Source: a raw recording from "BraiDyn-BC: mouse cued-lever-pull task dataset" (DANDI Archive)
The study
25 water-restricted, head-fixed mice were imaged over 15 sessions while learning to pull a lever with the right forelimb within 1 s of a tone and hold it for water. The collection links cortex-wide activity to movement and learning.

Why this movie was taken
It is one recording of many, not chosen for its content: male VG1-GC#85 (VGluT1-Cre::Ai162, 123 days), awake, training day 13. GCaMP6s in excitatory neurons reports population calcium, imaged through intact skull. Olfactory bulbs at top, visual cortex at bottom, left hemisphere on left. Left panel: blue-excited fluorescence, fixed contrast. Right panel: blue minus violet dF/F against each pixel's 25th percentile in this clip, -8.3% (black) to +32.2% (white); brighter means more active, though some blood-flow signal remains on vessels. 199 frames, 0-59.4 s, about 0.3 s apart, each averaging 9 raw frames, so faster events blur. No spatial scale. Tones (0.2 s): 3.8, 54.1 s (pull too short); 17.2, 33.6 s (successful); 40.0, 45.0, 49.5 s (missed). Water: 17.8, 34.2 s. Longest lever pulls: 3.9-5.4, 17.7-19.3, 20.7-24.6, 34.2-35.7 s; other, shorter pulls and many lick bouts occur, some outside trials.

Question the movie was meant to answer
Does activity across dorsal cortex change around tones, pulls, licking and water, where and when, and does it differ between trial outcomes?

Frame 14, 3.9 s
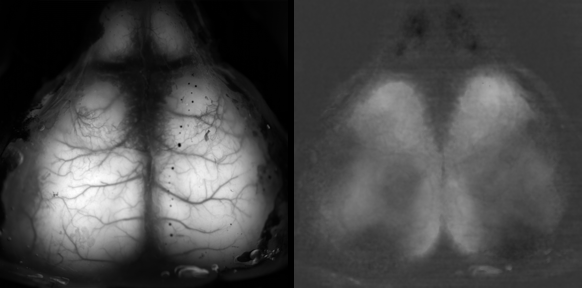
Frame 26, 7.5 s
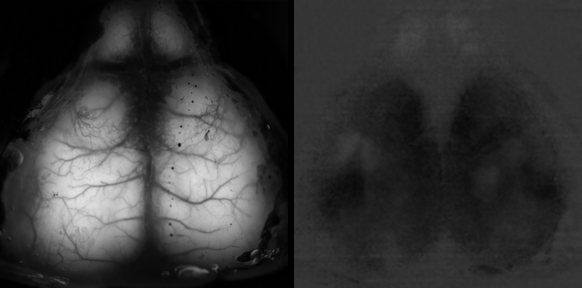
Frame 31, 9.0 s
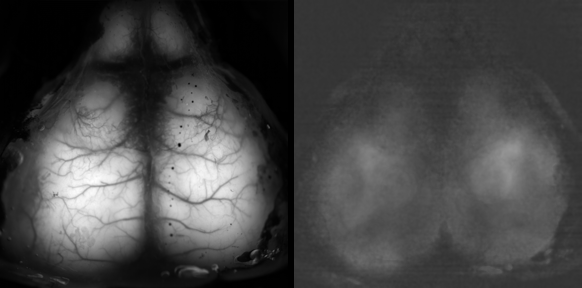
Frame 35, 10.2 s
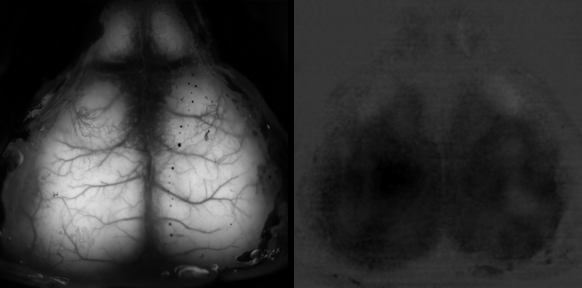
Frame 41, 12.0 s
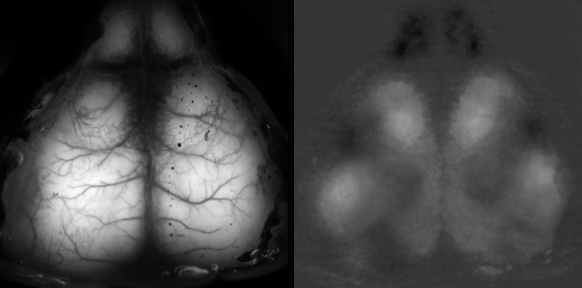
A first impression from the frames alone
Limb cortex is held down while frontal and whisker cortex ignite around it. Seen: at 3.3, 11.7, 16.8 and 28.8 s, medial frontal cortex and lateral patches (presumed barrel fields) rise while a sharply bounded dark area stays between them. It occupies the same territory that becomes the brightest limb and trunk area seconds later. At 17.1 s nearly all cortex is raised, yet a small dark core remains on the left. The later state is the inverse, with bright limb cores around dark barrel fields (20.1, 25.2, 37.2 s). Established: local inhibition, loss of sensory drive and arteriole-scale blood-volume change can each produce focal dips. Inference: whisker-motor and limb-body states may be partly exclusive, so a bout would be a switch between two opposed maps more than a front-to-back wave. Shared rises such as 23.7 and 55.8 s show the opposition is not absolute.

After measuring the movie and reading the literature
Before licking, limb cortex often lags frontal cortex
In 33 of 47 licking bouts from four recordings of three mice, limb cortex was dimmer than frontal and presumed whisker cortex just before the first lick and brighter about a second later; it was almost never pushed below its own recent low, and the blood-flow subtraction exaggerated the dark patch.

Tests that came out against or could not be run come first. The dark limb state does not itself predict a limb takeover: limb overtakes the surround within 2.1 s after 47 of 59 events, no more than at random times. Frontal leads limb in only 4 of 6 movies, with zero lag in 2. Whisker video, measured violet, spikes and interneuron recordings were unavailable, so cause is untested.

What is seen: at 3.3, 11.7, 16.8 and 28.8 s, medial frontal and lateral, presumed barrel, cortex rise while limb cortex between them stays low; later the picture inverts. Visual cortex is often low too. Around lick onset, limb is dimmer than these areas just before and brighter 1.2 s after in 33 of 47 bouts from four task movies of three mice, against 11.9 by chance; the same count holds in uncorrected blue. Fourteen bouts fail, and the main movie contributes only 6 of 13. The rest movies have too few licks to test this.

Could processing make it? In part. Blue minus corrected, an estimate of violet, rises 3-6% in the limb core at these frames, with matching shape, and lags limb activity by 0.9 s with r = -0.82, as blood would. Subtraction adds a quarter to two thirds of the contrast, and alone makes the 17.1 s core. The other four cores survive any coefficient from 0 to 1. The estimate comes from 8-bit, gamma-coded video with damped dim pixels. Averaging nine frames and slow GCaMP6s blur lags near 0.3 s; a one-minute excerpt per session limits generality; black clipping hides troughs.

Is limb held down? Mostly not shown. It sits above its preceding trough at 4 of 4 named frames and falls below it in 4 of 59 events across six movies (blue 2 of 61). But it is below its quiet-frame mean at 4 of 4 named frames corrected (1 of 4 blue), and in 12 of 59 events (8 of 61 blue). Two short raw dips occur while frontal stays raised. Raw limb-front correlation is positive in 6 of 6 movies and negative after global regression in 6 of 6; that negativity exceeds distance-matched regions clearly in 3 of 6.

Limb level follows the movement sensor more than frontal in 6 of 6 movies, though barrel follows it too in three task movies. Delayed recruitment with movement is the best account, inferred, at about 65%.

The nearest opened paper, PMC12307678, reports brief secondary motor and longer limb activity around pulls, but similar onsets. Only the pre-lick limb deficit is left as new, and it is a modest addition.

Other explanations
1. Active suppression or mutual exclusion. For: two brief dips in raw blue, limb below quiet mean in 12 of 59 events (8 of 61 blue), limb-front negativity beyond matched regions in 3 of 6 movies. Against: raw limb-front correlation positive in 6 of 6; below the prior trough in 4 of 59 events (2 of 61 blue). Opposite-direction steps are below a shift null in 6 of 6, but that null ignores the shared global signal, so it is weak evidence. About 20%.
2. Blood-flow artefact as whole cause. For: estimated violet core matches in place and time; the 17.1 s core vanishes in blue. Against: deficit remains in blue at 4 of 4 named frames and in 33 of 47 lick bouts. As whole cause about 7%; as contributor very likely.
3. Calcium-dependent 405 nm signal. The 0.6-1.5 s lag favours blood, but zero-lag r is -0.48 in the main movie; not excluded as a contributor.
4. Arousal or global state, with limb differing only in gain. Fits zero-lag movies and positive raw correlations; does not readily fit limb being low while frontal is high. About 8%.
5. Baseline, clipping or global regression. Sets the sign of 'dark' and clips troughs; regression alone does not explain 3 of 6 movies but could explain the other 3.

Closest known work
Nearest opened: PMC12307678 (passages), same data; frontal activity brief, limb S1 longer around pulls. Left as new: only a limb deficit relative to frontal/barrel before licking.
PMC8285666 (opened, passages): whisker detection with delayed licking; whisker and frontal activation with transient orofacial suppression confirmed by spikes. Limb/trunk areas are listed among areas showing the gradual delay-period rise, so it does not show limb coming later (my first draft misread this).
PMC5328594 (opened, passages): a barrel neuron's map joins barrel and motor cortex of both hemispheres, specific relative to hindlimb; no limb suppression read.
PMC10120783 (opened, passages): locomotion; M2 at transitions, largest activation in S1 nodes during steady walk.
PMC12119086 (opened, passages): hemodynamic occlusion is large, heterogeneous and behaviour-linked.
PMC12358812 (opened, passages): GABA sensor imaging; does not test this.
PMC13746218 (opened, abstract only): rotational mode at rest predicts cued pulls; no area detail.

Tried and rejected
- Limb never below quiet level (my first draft): withdrawn; at the named frames it is below in 4 of 4 corrected, 1 of 4 blue.
- Frontal leads limb everywhere: withdrawn; 4 of 6 movies, zero lag in 2.
- Dark state predicts a limb switch within 2.1 s: not supported, 47 of 59 is at base rate (blue 53 of 61).
- Opposite-step counts as proof against opposition: downgraded, null ignores shared global signal.
- Global regression as sole cause: rejected for 3 of 6 movies, open for 3.
- Pure violet artefact: rejected except at 17.1 s, within the limits of an estimated violet.
- Regression coefficient for violet: slope -1.1 in limb, unusable because blood follows activity.
- Ten literature searches found no direct report of limb-whisker antagonism.

